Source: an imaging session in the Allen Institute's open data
# A small turn of the eye changes which neurons see the picture

A neuron in the upper layers of one mouse's visual cortex ignored its favourite photograph almost nine times out of ten. It looked hopelessly unreliable, but it was not. When the eye was turned to one side, the neuron answered 96% of flashes of that photograph. With the eye near the middle it answered 1%, and another neuron, about 120 micrometres away, took over.

Most of the well-driven excitatory cells in this patch of cortex behaved in a similar way, if less sharply. The picture determined which cells could respond, the position of the eye chose among them, and running went with a larger response. Three other cells worked the opposite shift. They fired in the blank gaps between pictures and supplied just over half of all activity detected when the screen was empty.

## The circuit and the experiment

Layer 2/3 of primary visual cortex (V1) receives visual signals largely through layer 4 and passes them to higher visual areas. Each excitatory neuron there responds to patterns within a small region of the retina, its receptive field. Local inhibition keeps firing sparse, and the animal's state adjusts its strength.

The Allen Institute imaged 59 excitatory cells, 175 micrometres deep in V1, in a six-month-old female mouse. The cells made the calcium indicator GCaMP6f. A brief rise in its fluorescence, called a transient here, mostly marks a burst of spikes. Single spikes usually go undetected in such recordings (Huang et al., 2021), so a "silent" cell may still have fired a little.

The mouse was head-fixed on a running disc. She had been trained, with other pictures, to lick for water when a repeating picture changed, but on this day the spout was withdrawn. The eight photographs were still fairly new, seen in just one earlier session. For an hour, a picture flashed for a quarter of a second, followed by half a second of grey. It changed 351 times, and 188 flashes were omitted. Five minutes of grey screen came before and after, and ten repeats of a 30-second film ended the session.

All measurements below come from this one session. Eye angles rest on an assumed calibration and could be off by about a third.

## Each picture recruits a few cells

Activity depended on picture identity in 39 of the 59 cells. Of these, 22 were clearly driven, meaning that their average response rose above the recording noise of a single trial. Fourteen were weakly driven, and three were the gap cells described later.

Eighteen of the 22 were onset cells, which reached half their peak a median of 120 milliseconds after the picture appeared. Four were offset cells, which did so 20 to 100 milliseconds after it vanished, although the earliest may really be a slow response to the picture itself. Selectivity was sharp: a typical cell's second-best picture evoked about a fifth as much as its best.

An average flash and the gap after it contained transients in only 1.4 cells. The median clearly driven cell answered just 14% of flashes of its best picture, where an answer means a detectable transient. Yet graded activity across the population identified the picture on 75% of held-out flashes, against 12.5% by chance. Such sparseness is usual for this layer (Garrett et al., 2020). It probably arises because a cell needs a close match to its receptive field to overcome inhibition.

## Eye position decides which cells answer

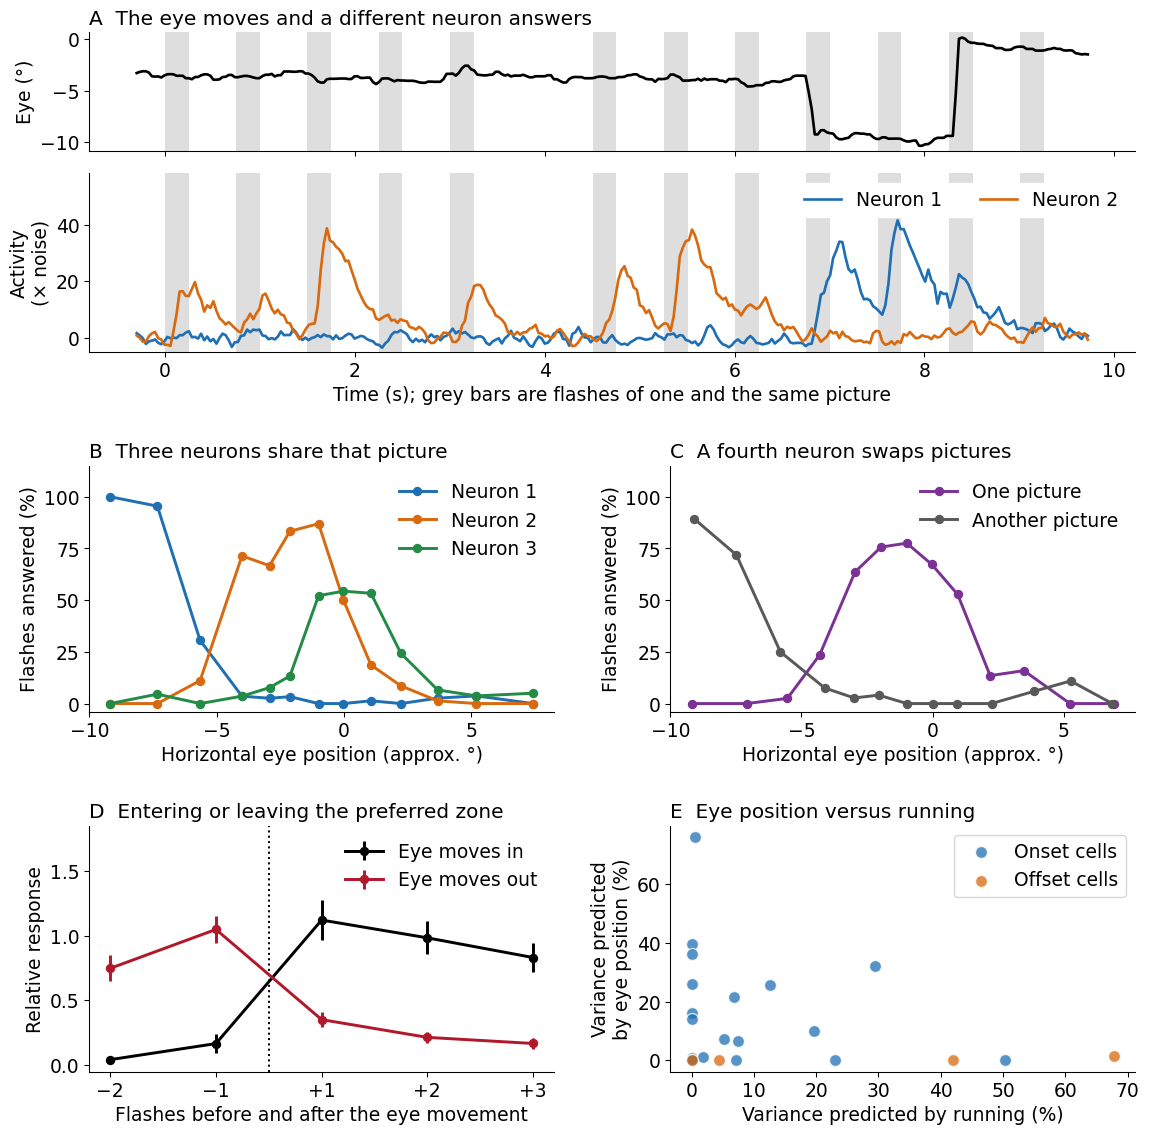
Head-fixed mice make quick, mostly horizontal eye movements called saccades (King et al., 2023). This mouse made about eight a minute, typically of about 9 degrees, and kept her eye within a 14-degree span 90% of the time. Each saccade moved the picture across the retina.

For 15 of the 18 onset cells, horizontal eye position improved predictions of held-out responses beyond what running, pupil size, brain movement, repetition and elapsed time could offer. Among those 15, the median cell answered 49% of flashes in the most favourable fifth of eye positions and under 5% in the less favourable half. In the eight cells whose preferred zone lay wholly within the eye's range, that zone was only about 5 degrees wide at half height.

Cells that preferred the same picture could divide the eye's range among themselves (panels A and B). The handover was immediate. When the eye entered a cell's zone between two flashes of the same picture, the chance of an answer jumped from 4% to 65%. When it left, the chance fell from 60% to 15% or less (panel D shows response size). The new level largely persisted over the following flashes, so it was more than a reaction to the movement. Each cell's zone was also stable: tuning in the first and second half-hours had a median correlation of 0.88.

One neuron points to the mechanism (panel C). With the eye near the middle, it answered 69% of flashes of one picture and 2% of another. With the eye to one side, the figures were 0% and 79%. A general change in excitability, or a cell slipping out of focus, would have affected both pictures alike. A reversal is what one expects if eye movements carry different parts of each photograph into a fixed receptive field. Receptive fields were not mapped, so this remains an inference. It would make these neurons resemble classical simple cells, which need an edge in just the right place.

The effect was not universal. None of the four offset cells clearly showed it. Nor did the most strongly driven onset cell, which answered 90 to 93% of flashes of its picture whether the eye was left, centre or right. It may be a position-tolerant complex cell, or it may have faced a long horizontal feature that looks the same after a sideways shift. Eye position alone predicted anything from none to 76% of flash-to-flash variance, and only about a tenth in the median clearly driven cell. In some cells running mattered far more (panel E).

Much of the variability that cells shared had the same visible causes. Among 26 pairs with a common best picture, flash-to-flash correlations averaged 0.16 in size, and nearly half were negative. Their size fell to 0.06 once eye position, running, pupil and time were accounted for.

## Responses nearly triple during running

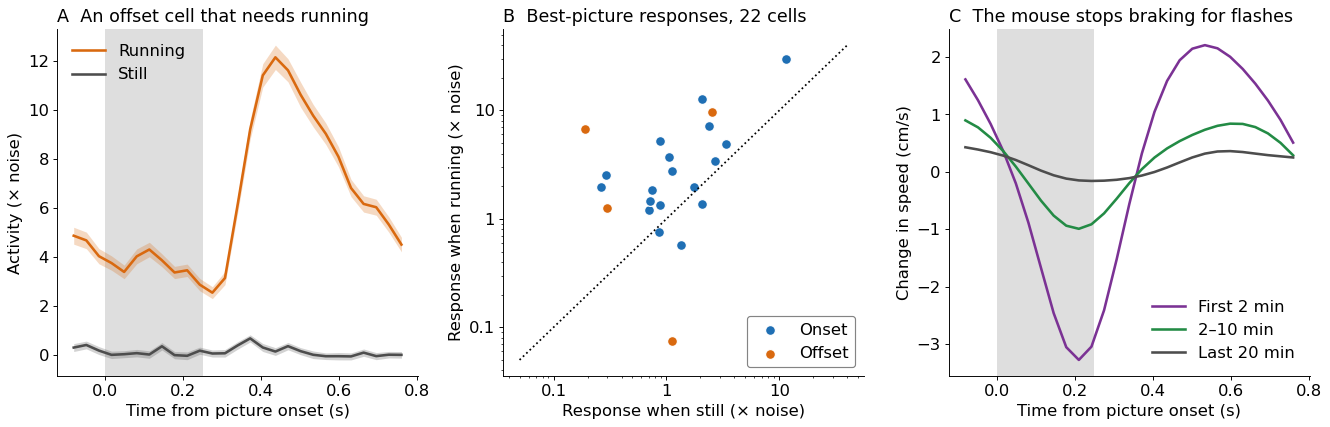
The mouse ran for 47% of the hour. At equal eye position and time in the session, running went with a median 2.8-fold larger calcium response to the best picture. Because the indicator favours bursts, the change in spike rate may be smaller. Nineteen of the 22 clearly driven cells were significantly enhanced and two were reduced (panel B shows unadjusted responses). The population identified the picture on 87% of flashes during running and 63% during stillness. On the grey screen, the typical driven cell was almost silent whether or not she ran. Running may therefore amplify visual input, or add a drive too weak to cause bursts on its own.

For one offset cell, running was closer to a switch (panel A). It answered 73% of 250 flashes of its best picture while the mouse ran, and one of 310 while she stood still. The difference survived matching for pupil size, a common index of arousal. Across cells, allowing for pupil size lowered the median gain to 2.0, so general arousal may account for part of the effect.

Running gain is well established in V1. One proposal is that VIP interneurons, which are active during running, inhibit other inhibitory cells and so release excitatory ones. That account is disputed, because those other interneurons also become more active during running with visual stimulation (Pakan et al., 2016). Whatever its source, a modest extra drive could produce the switch-like case in a cell sitting just below its threshold for bursting.

The running itself changed over the hour (panel C). In the first two minutes the mouse ran almost without pause and slowed for the flashes, her speed swinging by 5.5 cm/s in each cycle. The swing shrank to 1.8 cm/s over the next eight minutes. In the last twenty it was 0.5 cm/s, no more than chance, and she ran only a third of the time. One guess is that she began by inspecting each picture as in the rewarded task and then gave up. Simple habituation would look similar. At a given running state, the cells' activity identified pictures about as well in the last third of the hour as in the first: 83% against 87% when running, and 64% in both when still.

## Three cells fire between the pictures

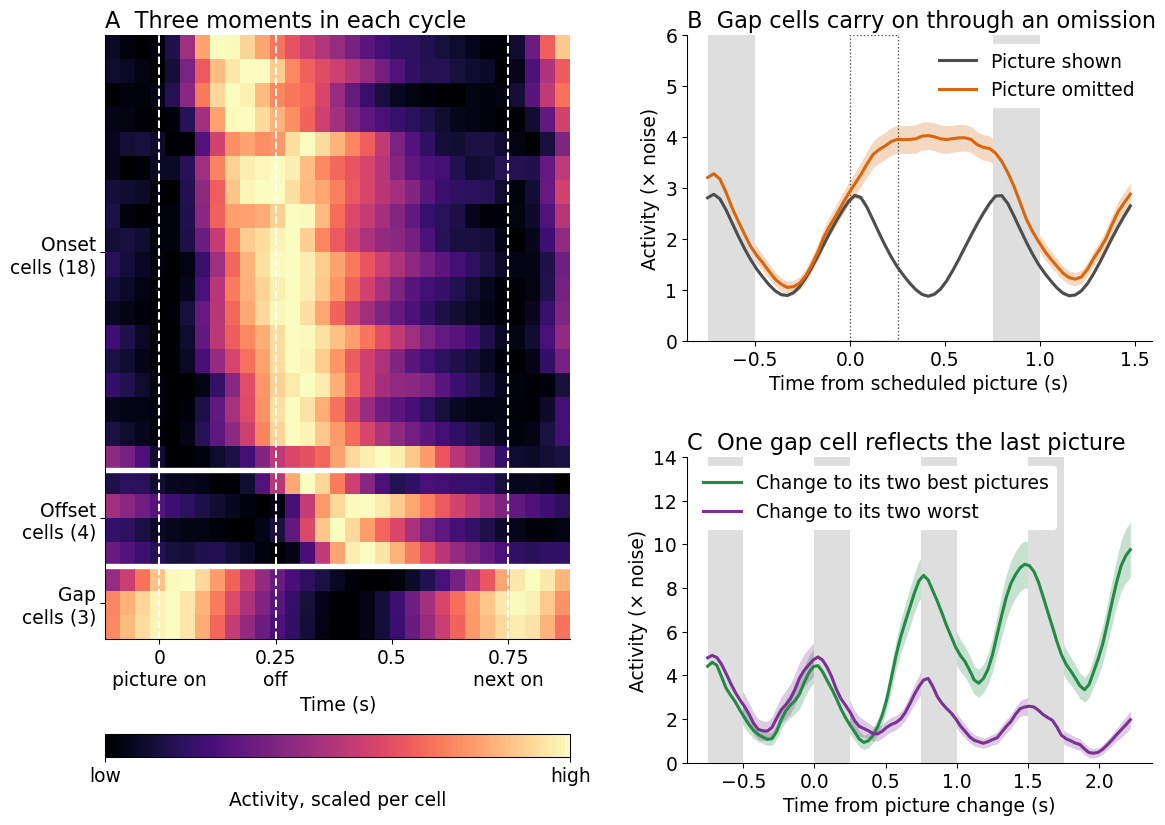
Onset, offset and gap cells filled successive parts of each cycle (panel A). The three gap cells lost activity when a picture appeared. They then climbed during the grey interval, reaching half their peak 350 to 440 milliseconds after the picture vanished and peaking as the next one arrived. Although only 5% of the sample, they produced 36% of all transients during the hour and 56% of those during the long grey periods. Their gap activity was two to seven times greater during running.

They were also the only cells significantly more active when a picture was omitted, reaching three to five times their usual level for that part of the cycle. This could be mistaken for a signal of surprise, but the timing argues otherwise (panel B). The rise began before the picture was due and continued smoothly. On average it then levelled off, and activity stayed high until a picture finally came. The cells also fired during the opening grey period, before any rhythm had begun. One of them gave 15 to 19 transients a minute when the mouse ran in front of the grey screen. It gave almost none in the five-minute film, although she ran for 79% of it. The other two fired at particular moments of the film.

The likeliest mechanism is a standing drive, stronger during running, that visual patterns interrupt through inhibition. An omission would simply let the drive continue. Electrical recordings in the same task likewise show visual cortical firing ramping through omissions without a distinct response (Nitzan and Buzsáki, 2025). Such ramps are typical of VIP interneurons viewing familiar pictures and rare in excitatory cells (Garrett et al., 2020). Here they occurred in cells labelled as excitatory, with pictures only in their second session.

Two features go beyond simple release from inhibition. First, gap activity depended on the picture just shown. In the clearest cell it was about six times greater after two of the pictures than after two others, and a difference appeared after a single flash of a new picture (panel C). That cell also fired more than twice as often during the hour of pictures as on unbroken grey. From these three cells alone, the preceding picture could be identified 22% of the time while the screen was blank. Rebound from picture-specific inhibition, or a retinal afterimage, could leave such a trace.

Second, two of the gap cells kept a preference for eye position during the long grey periods. The relation was modest, with correlations of 0.27 and 0.20 after allowing for running, pupil and brain movement. These cells may receive a signal about eye position or posture. They may instead be seeing the edge of the monitor.

## A new picture earns a brief, modest boost

The first flash of a new picture evoked a median 1.4 times the response to later repeats, after allowing for eye position, running and leftover calcium. By the second flash the ratio was already below 1.1. The effect was significant across the 22 cells but in only three individually, and without those allowances it was 1.2 and not significant. The pooled glow of the surrounding axons and dendrites showed a larger boost, 1.9-fold.

An omission also refreshed that pooled response, raising it about 1.4-fold even though the same picture returned. The 22 cells leaned the same way, but too variably to be sure. In the surrounding tissue, then, a pause gave a little under half the boost that a change did. This fits adaptation of the recently used pathway, perhaps through synaptic depression that recovers over a second or more. Adaptation could explain both effects without a dedicated change detector, though this session cannot exclude one. For many onset cells, a saccade altered the response far more than the newness of the picture did.

## Different cells take over on grey and during the film

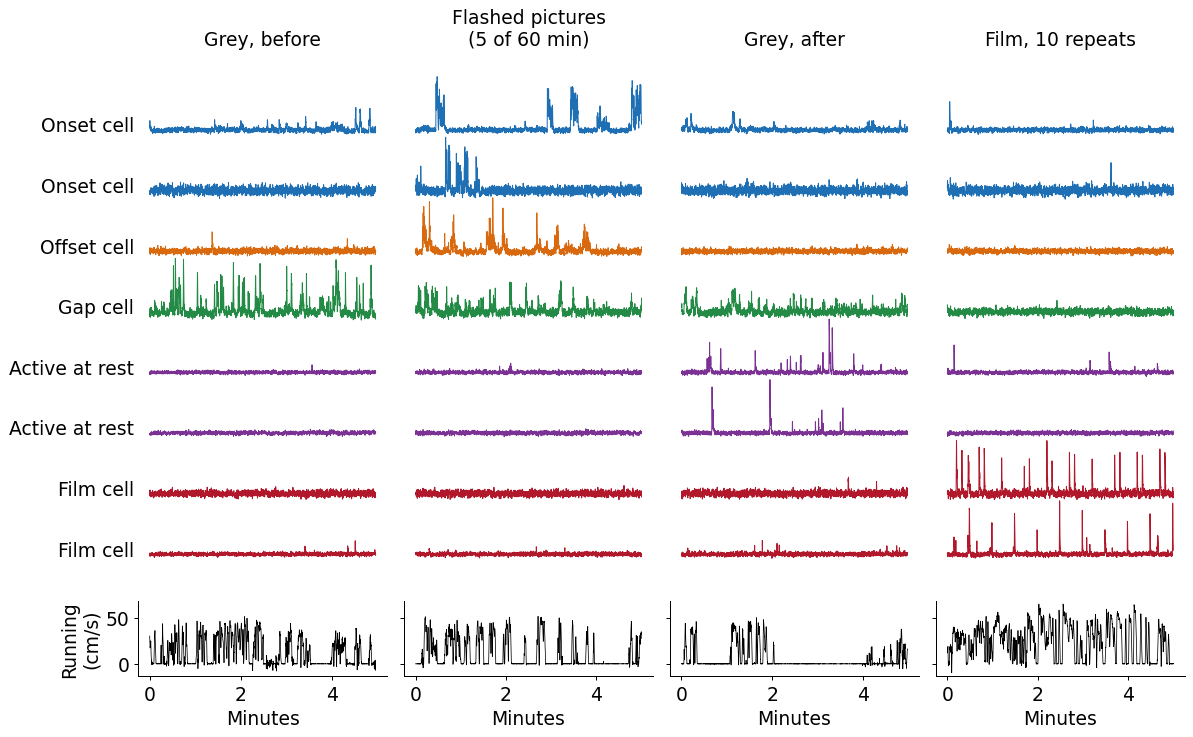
The rows above show eight selected cells, each on its own fixed scale. Activity without a stimulus showed no sign of being a faint copy of the evoked activity. In ten minutes of grey, 24 of the 59 cells gave no transient, including half of the clearly driven ones. Apart from the gap cells, a cell's rate on grey said little about its rate during pictures (rank correlation 0.13). Cells that shared a best picture were no more correlated on grey than cells that did not, close to zero in both cases. With so few transients, weak shared structure could have been missed.

A few cells were most active after the pictures ended. The 20 cells without a dependable picture preference gave 6 transients in the first grey period and 78 in the second, mostly from four cells. Within that second period they fired about eight times as often during rest as during running, the reverse of the gap cells, although the mouse ran for only a minute of it. During the hour of pictures, those four favoured rest only about twofold, and the 20 as a group showed no preference. The four may be held down by inhibition in the active state and released in quiet wakefulness. Their rise between the two grey periods is less secure, since the mouse rested more in the second and three of the four had become brighter.

A cell's response to the pictures did not predict whether it would answer the film. Seventeen cells responded reproducibly across its repeats. Five of them were among the 22 clearly driven by pictures, close to the six expected by chance. One offset cell gave 751 transients during the hour of pictures and none in the film. Another cell gave just nine in that hour, then fired at the same moment in all ten repeats of the film. It was probably waiting for a feature, such as motion, that eight still photographs did not contain.

Fourteen cells, about a quarter, responded dependably to neither pictures nor film. They gave a median of 13 transients in 75 minutes. Given how narrow the demands of their neighbours were, some may simply never have met the right pattern at the right eye position. Others may have been too dim to reveal their firing.

## What this session cannot settle

Nine of the 22 clearly driven cells changed strength over the hour, six downward and three upward. It is tempting to read this as learning about new pictures. However, response changes tended to follow changes in each cell's resting brightness (rank correlation 0.56), which suggests that the focal plane drifted. One cell lost nearly 90% of its response with little change in brightness, so some of the change may be biological. Slow drift cannot explain responses that switch within a second of a saccade.

Much of the imaged field was dim. The 59 cells probably over-represent active neurons, and one or two may be dendrites rather than cell bodies. Their proportions should not be taken as a census of layer 2/3, and no inhibitory cell was identified or recorded. What the session does show is that a cell's "preferred picture" can depend on a few degrees of eye position, and that in some cells much of the apparent unreliability can be traced to the eye and the legs.

